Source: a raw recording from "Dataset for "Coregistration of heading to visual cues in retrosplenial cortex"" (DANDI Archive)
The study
The authors image calcium activity in mouse posterior dysgranular retrosplenial cortex, in local excitatory neurons or incoming axons, while an awake head-fixed mouse's heading relative to a cued chamber wall changes. They ask how this cortex relates the sense of heading to visual landmarks.

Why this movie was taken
It is one of many recordings, not chosen for its content. A motor turns the wall and floor around male mouse SKKS080; the wall has one black cue on a noise pattern. This is the first rotation block, lit according to the protocol. Excitatory neurons express GCaMP6s (Emx1-Cre), brighter when calcium rises with firing. Two-photon imaging; left panel fluorescence, right panel dF/F against each pixel's 25th percentile in the clip (black -18.3%, white +197.1%). Pixels are 2.18 µm, about 785 µm across each panel. There are 150 frames, 0.4 s apart, 0 to 59.6 s (timed at 10 raw frames/s as in the paper; the file states about 20). Heading starts at 315 degrees; full turns are completed at 12.6, 24.4, 37.0 and 49.5 s. Cue position was not recorded. Each frame averages four raw frames; sideways motion is corrected, but focus shifts remain and may change the whole field. Bleaching is uncorrected.

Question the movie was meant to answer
Does the activity of individual neurons vary with heading relative to the chamber, and is any such relation repeated from turn to turn?

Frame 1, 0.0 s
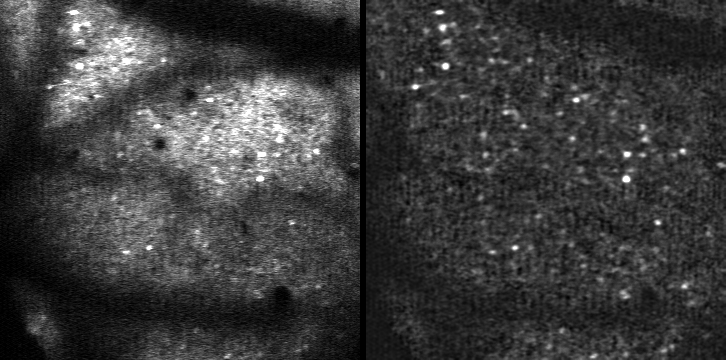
Excitatory neurons of the posterior dysgranular retrosplenial cortex are being watched as the visible world turns around a stationary head. From other work, retrosplenial cortex receives visual cortical and anterior thalamic input, with the visual share larger in its posterior part [PMC13181125]. With the head fixed, the vestibular organs report no turning, so any heading-related firing here must lean heavily on the cue and the moving wall pattern, though running or arousal could also drive cells.

At the start, at 315 degrees, about 60 compact, soma-sized spots, about 10 to 15 µm across, stand well above their own low-activity levels. The tissue between them is not silent: it sits about a quarter above its own low level, as active neuropil or an unbleached start would produce. The strongest cells lie scattered among quiet neighbours, with no obvious map of activity. One active spot near the field's edge has a thin process, probably a dendrite. Broad dark bands are probably surface vessels shadowing the cortex, setting apart a bright island of tissue and a dimmer zone across the field from it, all in one focal plane. The small round voids are probably vessels diving inward.

GCaMP6s decays over about a second or more, and each turn takes roughly 12.4 s, so calcium will trail firing by tens of degrees. One frame cannot show tuning: a heading-tuned cell should brighten again at the same heading each turn.

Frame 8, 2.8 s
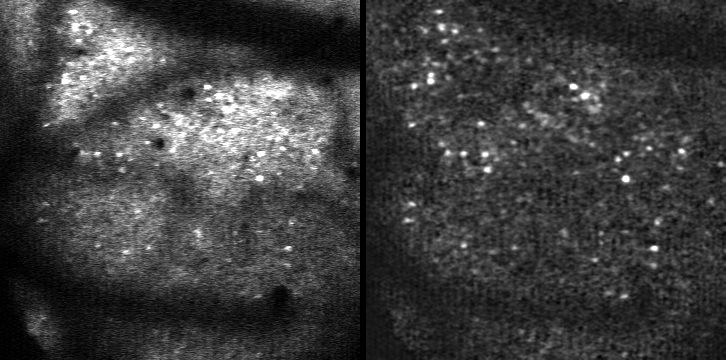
The active set of neurons turns over and then the whole tissue lights up together as the world sweeps through about 65 degrees. One neuron of the opening set fades within about a second. Several others peak at 1.2 to 1.6 s and have lost about half or more of their signal by 2.8 s, about as fast as GCaMP6s clears after a burst. A neighbouring pair in mid-field, already partly active at the start, brightens at 2.0 s and stays up. A sustained cell at the margin of the brightest tissue stays bright throughout, so it shows no heading preference yet.

From 2.0 s a shared rise overlies these handovers. By 2.8 s the number of bright cells has doubled, from under 40 to over 70, and the neuropil between them has climbed by about a tenth in every part of the field. In mouse visual cortex, neuropil also rises and falls coherently across large areas independently of the stimulus [PMC5519560], so running or arousal is the likeliest cause here, with a focus shift possible. Such a rise could mimic tuning in many cells at once. The test is whether the mid-field pair returns about 12.4 s later.

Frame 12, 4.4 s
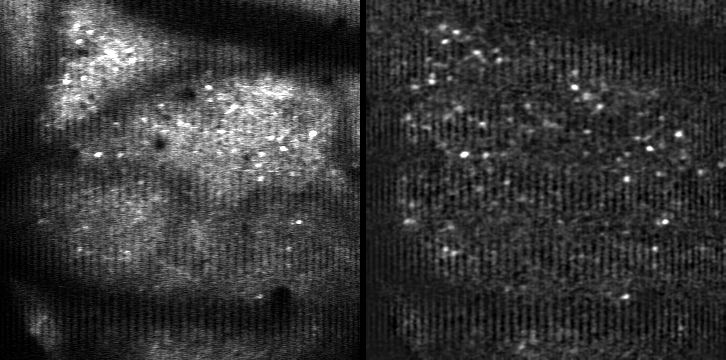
The shared surge peaks and begins to drain while individual neurons keep changing places, as the world turns another 40 degrees or so. Nearly 100 cells are bright at 3.2 s, the broadest activation so far, and about 60 at 4.4 s, while the neuropil falls back with them everywhere.

Cell-specific changes show through this common wave. In a row of left mid-field cells, one neuron that switched on at 2.8 s steps up again at 4.0 s and is among the strongest at 4.4 s, while the cells beside it fade. In the dimmer tissue, one cell declines as another nearby rises from 3.2 to 3.6 s. Two cells at the edge of the brightest tissue also climb by 4.0 s. In the small group there, one member stays bright while its partner and the surrounding diffuse signal fade.

Opposite changes in such close neighbours are hard to explain by focus shift or brain-wide arousal alone, so they probably reflect different inputs to individual cells. Slow GCaMP6s decay means dimming cells stopped firing earlier. Fine striping at 4.4 s is electronic or scan interference, so faint cells then are unreliable. Tuning still needs a second turn.

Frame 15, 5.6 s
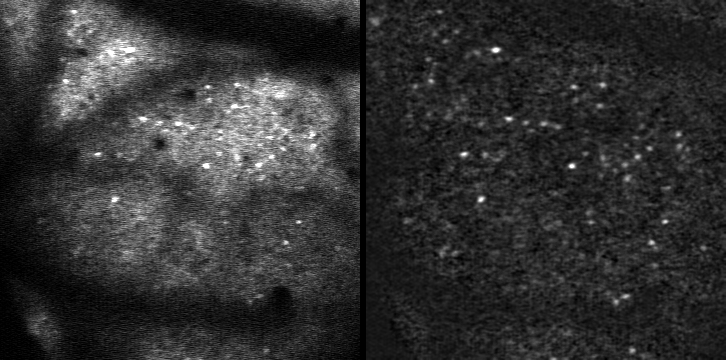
Another handover takes place as the shared surge drains away and the world turns through about 40 degrees, with new neurons igniting while the cells that led at 4.4 s wind down. A previously quiet cell in the left half of the tissue appears at 4.8 to 5.2 s and strengthens by 5.6 s. A mid-field cell and one in the vessel-bounded island, quiet or only weakly active before, then jump within a single frame, as a burst of spikes would produce. The strong left mid-field cell stays up but eases, so its firing has probably slowed while GCaMP6s clears.

A string of about four cells spanning roughly 100 µm behaves differently: some were partly active during the surge, and they strengthen or hold together from 4.8 to 5.2 s while the tissue around them dims. They may share an input, but a local focus shift or chance could also align them. Because other cells dim meanwhile, a uniform arousal signal is a poor explanation. If heading drives this string, it should return near 17.6 s.

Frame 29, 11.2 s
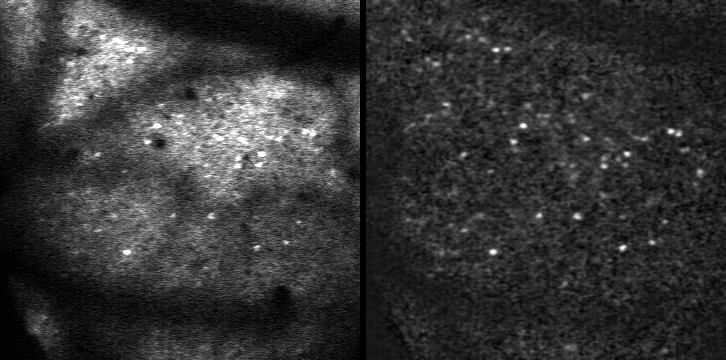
Over roughly another 170 degrees of turning, the population passes through a quiet spell and then recruits a new set of neurons. The string of cells seen at 5.6 s weakens by 8.4 s, when few cells remain strong. A neuron in the vessel-bounded island fires strongly from about 7.2 s, stays bright to 9.6 s and keeps about half its signal at 11.2 s, while a sustained neighbour there weakens only slowly, probably because it keeps spiking.

Two cells fire twice within one turn. A left mid-field neuron falls to about half by 8.4 s and jumps back at 8.8 s, while a central one peaks at 6.4 s, fades to a fifth by 10.0 s, then returns by 10.8 to 11.2 s. The left mid-field neuron has now been active over more than 200 degrees. That argues against a single narrow preferred heading, though overlapping cells or unrelated inputs are possible.

By 10.4 s about four cells within some 50 µm, around a small dark void, are active together; shared input is plausible. From 10 s the neuropil rises again across the whole field, a second shared wave at a heading more than 200 degrees on from the first, so it is not set by heading alone; running, arousal or focus could drive it. A thin process, probably a dendrite or axon, appears with it at 11.2 s. The first turn is not yet complete.

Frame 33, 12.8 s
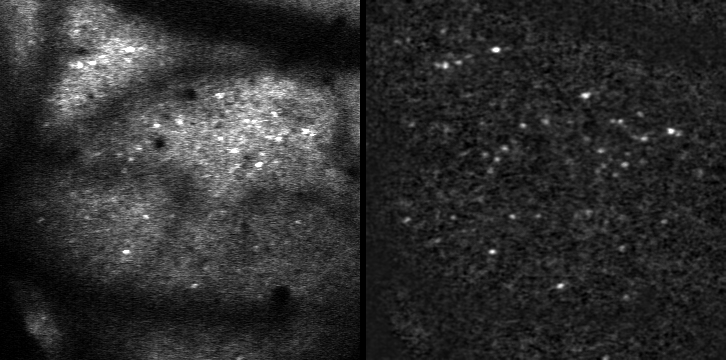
The population hands over again as the world turns about 45 degrees and completes its first full turn at 12.6 s. In the vessel-bounded island, a short row of neurons starts to rise at 11.6 s, peaks around 12.0 to 12.4 s and then eases, while a strong neighbour stays bright and the cell beside that one fades. A neuron in the brightest tissue climbs from 12.0 to 12.8 s, and a cell in the dimmer tissue rises at 12.4 s and is strong by 12.8 s, as a fresh burst would produce.

The shared wave crests at 11.6 s and roughly halves by 12.8 s. The group around the small void loses its shared peak, two central cells also decline, and the thin process and raised diffuse signal subside. A focus change could help explain that fall, but not why particular somata brighten against it.

Being back at 315 degrees gives the first repeat test. The row's leading cell and the climbing neuron in the brightest tissue were both active near this heading in the first second of the clip, and their positions match. That is what heading tuning would give, but the clip opened during high overall activity and this return falls on the heels of another shared wave, so the next turns must decide.

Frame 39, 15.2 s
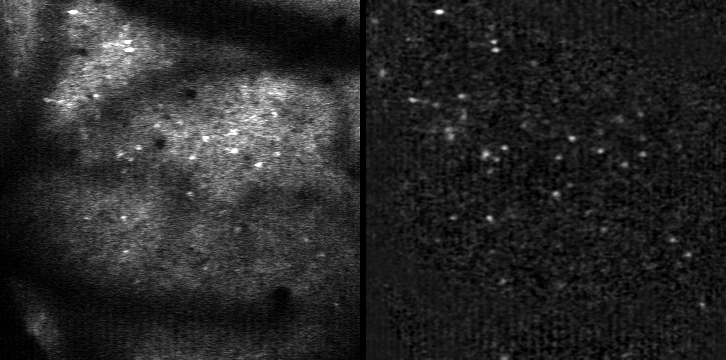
The second turn opens with a gradual handover, as the neurons that were strong when the world returned to 315 degrees wind down over the next 70 degrees or so. The island's short row fades by 13.6 s, and the leading cell in the brightest tissue is almost gone by 14.4 s, probably clearing calcium after firing stopped.

New cells ignite beside them. A left mid-field neuron jumps at 13.2 s, holds until 14.8 s next to an active neighbour, then eases. At 14.4 s a cell in the dimmer tissue appears while one about 75 µm away declines, and an island-edge cell switches on. By 15.2 s the long-active island cell has gained a partner about 20 µm away, which argues against a field-wide cause.

The mid-field pair was predicted near 14.4 s, and half of it returns: the neuron that jumps at 13.2 s sits exactly where one member did, and that member was likewise active from about 315 degrees onward in the first turn. The other member stays weak, so its earlier partnership was probably part of the shared surge. One cell repeating once is a candidate for tuning, not proof.

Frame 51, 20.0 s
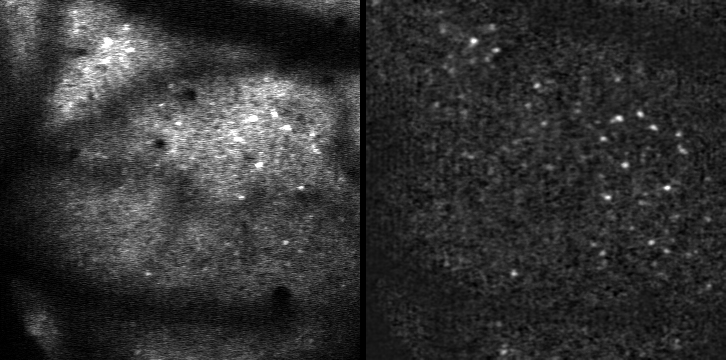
The population passes through a weaker phase and then recruits a different set of neurons as the world turns roughly 150 degrees further. Left mid-field and dim-tissue cells have mostly faded by 16.8 s, when neuropil is also at its lowest so far. In the vessel-bounded island, both partners dim, but one bursts again at 17.6 s and stays active, so it fires at more than one heading in this turn. Its neighbours then take turns: the leader of the short row, last seen near 300 degrees, fires at 18.4 to 18.8 s near 145 degrees and eases, while another cell is strongest at 19.6 to 20.0 s. The row leader is therefore not confined to one heading.

Toward the right, an elongated source, probably two touching cells, builds from 17.6 to 19.2 s. Other neurons there flash at 18.4 s and weaken, and several more ignite by 19.6 to 20.0 s as neuropil climbs across the whole field. That common onset could include running, arousal or a focus change, though opposite changes within the island imply cell-specific firing too.

The string predicted near 17.6 s does not return: its cells stay near baseline until at least 19.6 s, so in this turn heading alone does not bring them back.

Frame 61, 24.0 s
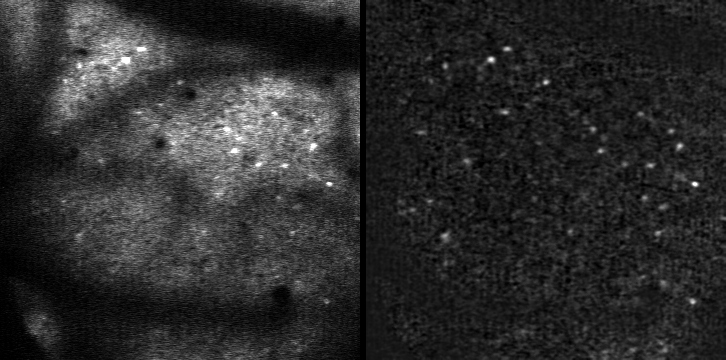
The second turn closes with several quick handovers, under two shared waves at 20.4 and 22.8 s, as the world sweeps about 120 degrees back toward 315. Many right-side neurons that ignited by 20.0 s halve in about 0.8 s, which is quick but within the clearance other cells show, so their firing probably stopped. Individual bursts follow: a central cell is strong at 20.8 to 21.2 s, a right-side cell climbs from 21.2 to 22.0 s and a left mid-field pair flares at 22.0 s, then all fade.

In the vessel-bounded island, one neuron rises by 22.4 to 22.8 s, a neighbour joins at 23.2 s, and the leading two remain active at 24.0 s. The first of them also fired from 10.4 to 12.4 s, so it repeats near the same heading one turn later. The short row's leader joins at 23.6 to 24.0 s, near 300 degrees as before, though weaker.

Other matched cells return as well. A right-side cell in the dimmer tissue, bright at 11.2 s, is bright again at 21.2 to 22.8 s, and an island cell that fired from 9.2 to 12.0 s fires from 20.8 to 23.6 s. Two right-edge cells ignite at 22.0 and 22.8 s and stay up. Both turns end in a shared wave, however, so a state change could have helped align them.

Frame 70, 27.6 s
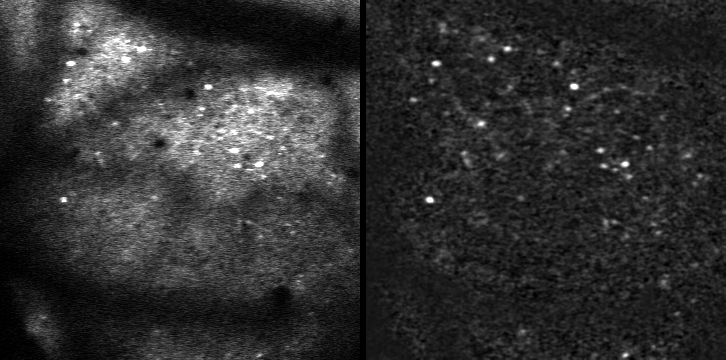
The third turn begins with single-cell handovers, then a broader joint rise as the world sweeps nearly 100 degrees. At the island's edge, a neuron with a short process is bright from 24.8 to 26.8 s and has lost about half its signal by 27.6 s. The island's leading cell dims by 25.6 s, then bursts again by 26.4 s. Firing before and after 315 degrees within a few seconds weakens the case for narrow tuning to that heading. A left mid-field neuron ignites by 26.0 s and stays strong; it is not a member of the earlier mid-field pair.

By 27.2 s about four cells around a small void are active together, followed at 27.6 s by several abrupt onsets, thin processes and diffuse signal. For the void cells this resembles 10.4 to 11.2 s, with at least one cell taking part both times, yet the heading differs by over 100 degrees, so running, arousal or focus explains their grouping better than heading. Two of the new onsets are different: a cell in the brightest tissue and a left mid-field cell both switched on at 2.8 s, at 22 degrees, and do so again now at 27 to 38 degrees, having stayed weaker at this point of the second turn. Heading may set which cells join while state sets whether they do. Right-edge cells fade meanwhile, probably falling silent.

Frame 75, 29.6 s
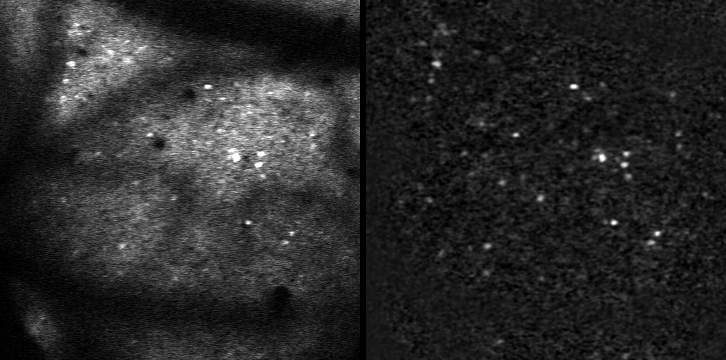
Activity narrows from the broad joint rise to fewer, stronger neurons as the world turns about another 55 degrees. Diffuse signal and thin processes peak around 28.0 s across the whole field and subside by 29.2 s, as a waning state-related input or returning focus would produce. The left mid-field neuron falls to about a third by 28.8 s, a rate GCaMP6s can follow, so it probably just stopped firing; striping at 28.4 to 28.8 s hides weak signal.

Against that decline, cells around the small void strengthen: one joins its bright neighbour by 28.8 s, and another across the void jumps by 29.2 s, so the group is not simply a passing focus artefact. A cell nearby in the brightest tissue stays active throughout.

Two cells in the dimmer tissue are strong by 29.2 s and a third by 29.6 s, spanning roughly 100 µm. They are not the first-turn string, which fired near this heading elsewhere in the field. The leading cell of that string is weakly active again from about 28 s, while its former partners stay low or show only a slight rise, so at most one member of the string repeats.

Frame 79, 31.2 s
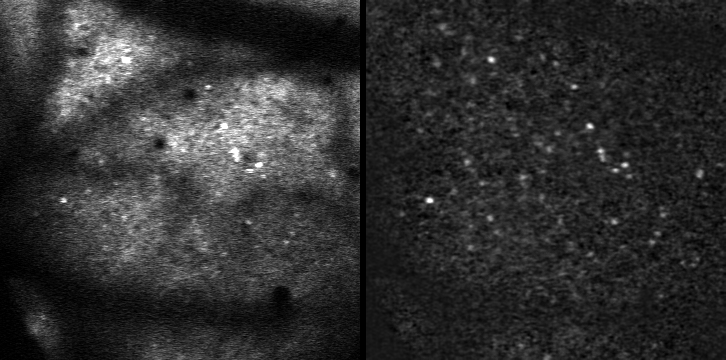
Firing passes to new neurons across widely separated parts of the cortex as the world turns about another 45 degrees and another shared rise in neuropil builds. The left mid-field cell that fired at 26 to 28 s, well down by 29.6 s, jumps at 30.4 s and stays strong, consistent with a second burst in one turn followed by continued firing or slow GCaMP6s decay. In the vessel-bounded island, one neuron dims by 30.4 s while another about 120 µm away rises, reaching high signal by 30.8 s. A cell in the brightest tissue ignites only at 31.2 s, near 137 degrees. These staggered onsets argue against a single focus shift.

The trio in the dimmer tissue mostly fades, though one member briefly strengthens at 30.0 s. Around the small void, the leading cell weakens while another strengthens at 30.4 s, so the group's membership shifts rather than the whole group switching off.

The island cells that led near this heading in turn two, at 18.4 to 20.0 s, are different neurons and stay quiet now, so the island as a whole is a poor unit for judging tuning. If heading drives the left mid-field burst, the same cell should fire again near 43 s.

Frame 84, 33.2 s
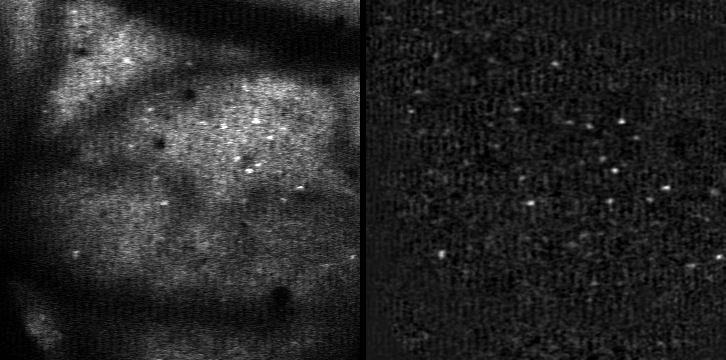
Firing moves from the left mid-field and island neurons to central cells, then to a scattered new set, as the world turns nearly 60 degrees. The shared rise crests at 31.6 s and has drained to near its low level by 33.2 s. The strong left mid-field and island cells halve between 31.2 and 32.0 s, a pace GCaMP6s allows, so both have probably stopped firing. A central neuron ignites at 31.6 s, peaks at 32.0 to 32.8 s and eases by 33.2 s, as a burst followed by slower firing would produce.

In the brightest tissue, the leading cell weakens after 32.4 s while a neighbour rises and holds. Beside the small void, one cell strengthens until 32.4 s and fades as another brightens at 33.2 s, so firing again passes between close neighbours. Several distant cells also appear abruptly at 33.2 s, against the falling neuropil, so they are not part of the shared rise; interference at 32.8 s may have hidden earlier onsets.

The leading cell in the brightest tissue is the same one that was strong around 20.8 s in turn two, but it came on about 55 degrees earlier this time. That is a loose repeat at best.

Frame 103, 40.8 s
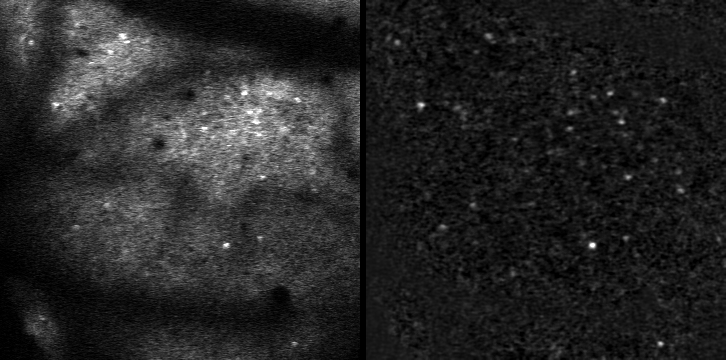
Firing passes from right-side neurons to a local group, then to a central cell in the dimmer tissue, as the world turns about 210 degrees and completes its third turn at 37.0 s. Right-side cells and a small-void cell take the lead in succession by 34.4 and 35.6 s. A cell in the left dim tissue is active from 35.6 to 39.6 s, across more than 110 degrees, so its response is broad or not set by heading.

The strongest repeat so far arrives near 285 to 310 degrees. Two right-side cells in the dimmer tissue, which fired around 22 to 23 s in turn two, both fire again at 36.0 s, and a right-edge cell that was also active then rises at 36.4 s. An island cell fires at 34.4 s, near 230 degrees, as it did toward the ends of turns one and two. This comes while neuropil is barely raised, so a shared state change explains it poorly.

In the brightest tissue, one neuron strengthens until 38.8 s, then fades as two neighbours within about 60 µm peak at 39.2 s beside a thin process, probably a dendrite. That handover implies cell-specific input. The island's row shows no strong return at 36.8 s; an island cell peaks only near 39.2 s, weakening the row as a candidate. The central cell in the dimmer tissue is strongest at 40.0 to 40.4 s and should recur near 52.5 s if heading drives it.

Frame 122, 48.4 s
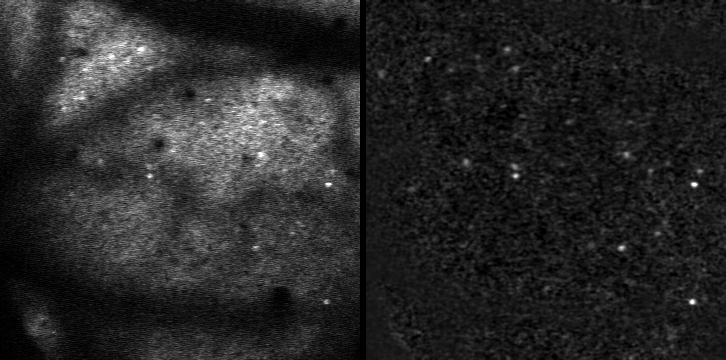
Firing peaks in a series of separate groups, falls quiet, then restarts as the world turns about another 230 degrees. The central cell in the dimmer tissue falls to about half by 42.0 s while an island cell and others take over. A cell in the brightest tissue leads at 42.8 to 43.2 s. Another there ignites at 43.6 s, near 137 degrees, and holds to 46.0 s before nearly clearing by 47.2 s; the same cell ignited at 137 degrees in turn three, so its onset repeats closely. A cluster in the right dim tissue, active at 44.8 s, also falls silent.

The left mid-field cell predicted near 43 s does fire again, but from 41.2 to 43.2 s with its peak at 42.0 s, about 50 degrees before its last peak in turn three. A different mid-field pair is active at 43.2 s, and a third pair only about 15 µm from that one fires at 48.4 s.

The lowest activity, with fewer than five bright cells, falls between 46.0 and 46.8 s and could reflect lower arousal or a focus change. The right-side group then returns out of that quiet: the two cells in the dimmer tissue fire by 47.6 to 48.0 s and the right-edge cell by 47.6 s, all at 245 to 280 degrees, their third turn in succession. The right-edge cell also has an earlier peak at 44.8 s, and an island cell that fired near this phase in every turn is active from 44.4 to 48.8 s, so the preferences are broad.

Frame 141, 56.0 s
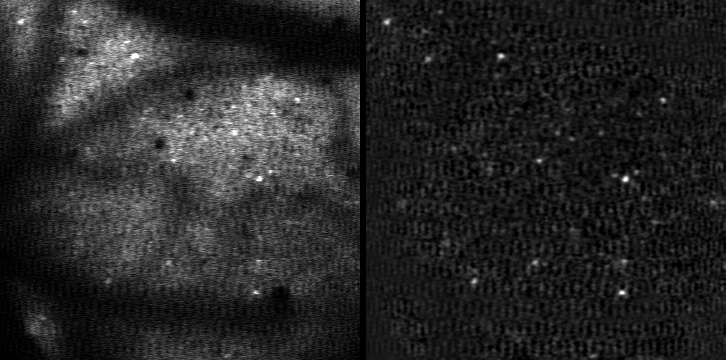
Firing leaves the right-edge cells and mid-field pair as the fourth turn closes at 49.5 s, and neurons in the vessel-bounded island, central tissue and dimmer tissue take over by 49.6 s. The island cell now leading was active near 315 degrees in turn one too, but as part of firing that spanned more than a whole turn; the island cells that led at the end of turn two are different ones. Island activity near 315 degrees is therefore not one cell repeating. This cell stays bright until 52.4 s. From 52.8 s neighbours about 15 µm away lead and keep the site active to 56.0 s, so the island's activity spans more than 180 degrees while individual cells fire for shorter times.

The central cell clears by 52.0 s. A cell below the small void is strong for most of 53.2 to 56.0 s, outlasting a weaker scattered rise around 53 s.

The prediction for the central dim-tissue cell fails: it stays near baseline from 52 to 54 s. Others do repeat in that window. At 52.4 to 54.0 s, near 35 to 65 degrees, the string's leading cell, a left mid-field cell and one in the brightest tissue fire as they did in turns one and three, though not clearly in turn two. A cell beside a large void ignites at 54.8 s near 93 degrees; it was also active at 41.2 to 43.2 s, one turn earlier, at 60 to 125 degrees.

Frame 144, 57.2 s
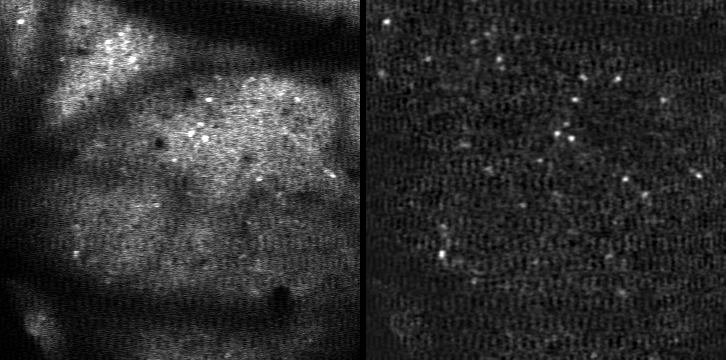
Firing moves from the cell beside the large void and the cell below the small void to a tight central group as the world turns about 40 degrees. Within the brightest tissue, one neuron jumps at 56.8 s while a neighbour about 30 µm away is still weak and matches it only by 57.2 s; a third stays faint, so the group is recruited in steps. Meanwhile the cell beside the large void fades gradually, consistent with GCaMP6s clearing after firing slows. In the left dim tissue, a close pair appears at 56.4 s, then one dims as a neighbour some 40 µm away ignites at 57.2 s.

This central pair is not the cell that fired near this heading at 20.8 and 32.0 s, which stays quiet. The pair's first neuron has fired in every turn but across widely different headings, most recently at 49 to 51 s, so it is active often rather than tuned to this one.

Island and right-edge cells rise together at 57.2 s as neuropil climbs by about a tenth across the field and the number of bright cells doubles, another shared wave that state or focus could drive. Interference at 56.4 to 56.8 s could have hidden earlier onsets.

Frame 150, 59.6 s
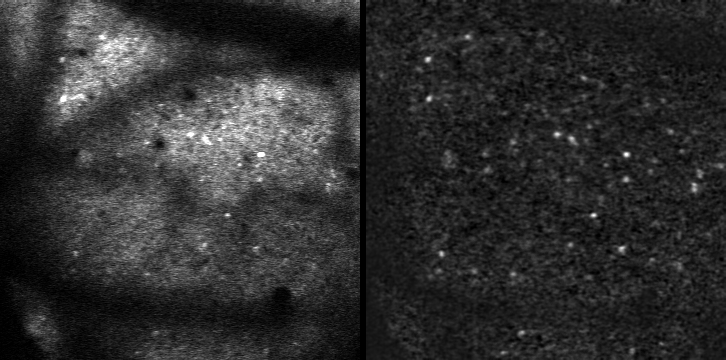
The central pair sustains its activity while firing spreads to separate cells over the last 70 degrees or so. Both members, about 30 µm apart, are strongest around 57.6 to 58.4 s and then ease, much as the left dim-tissue cell does, consistent with slower firing and GCaMP6s clearing. A right-side cell in the dimmer tissue ignites at 57.6 s, then an island-edge cell and a central dim-tissue cell at 58.4 s. To the right of the pair, one neuron peaks at 58.8 s and fades as another about 55 µm away takes over by 59.2 s, so these opposite changes probably reflect cell-specific input.

At roughly this final heading, turn four was barely out of its quiet spell at 47.2 s, so heading alone does not set how active the population is. Which cells fire is less free. As the world nears 240 degrees again, a right-side dim-tissue cell, an island cell and a right-edge cell all rise by 59.6 s. Each sits where a cell was active between about 200 and 310 degrees in all four earlier turns, which makes them the best heading-related responses in the clip.

The clip ends before turn five closes. Some neurons return in the same part of successive turns, over broad ranges and with variable strength. Because the turning speed is steady, a response to heading cannot be told from one recurring every 12.4 s without changing speed or direction.

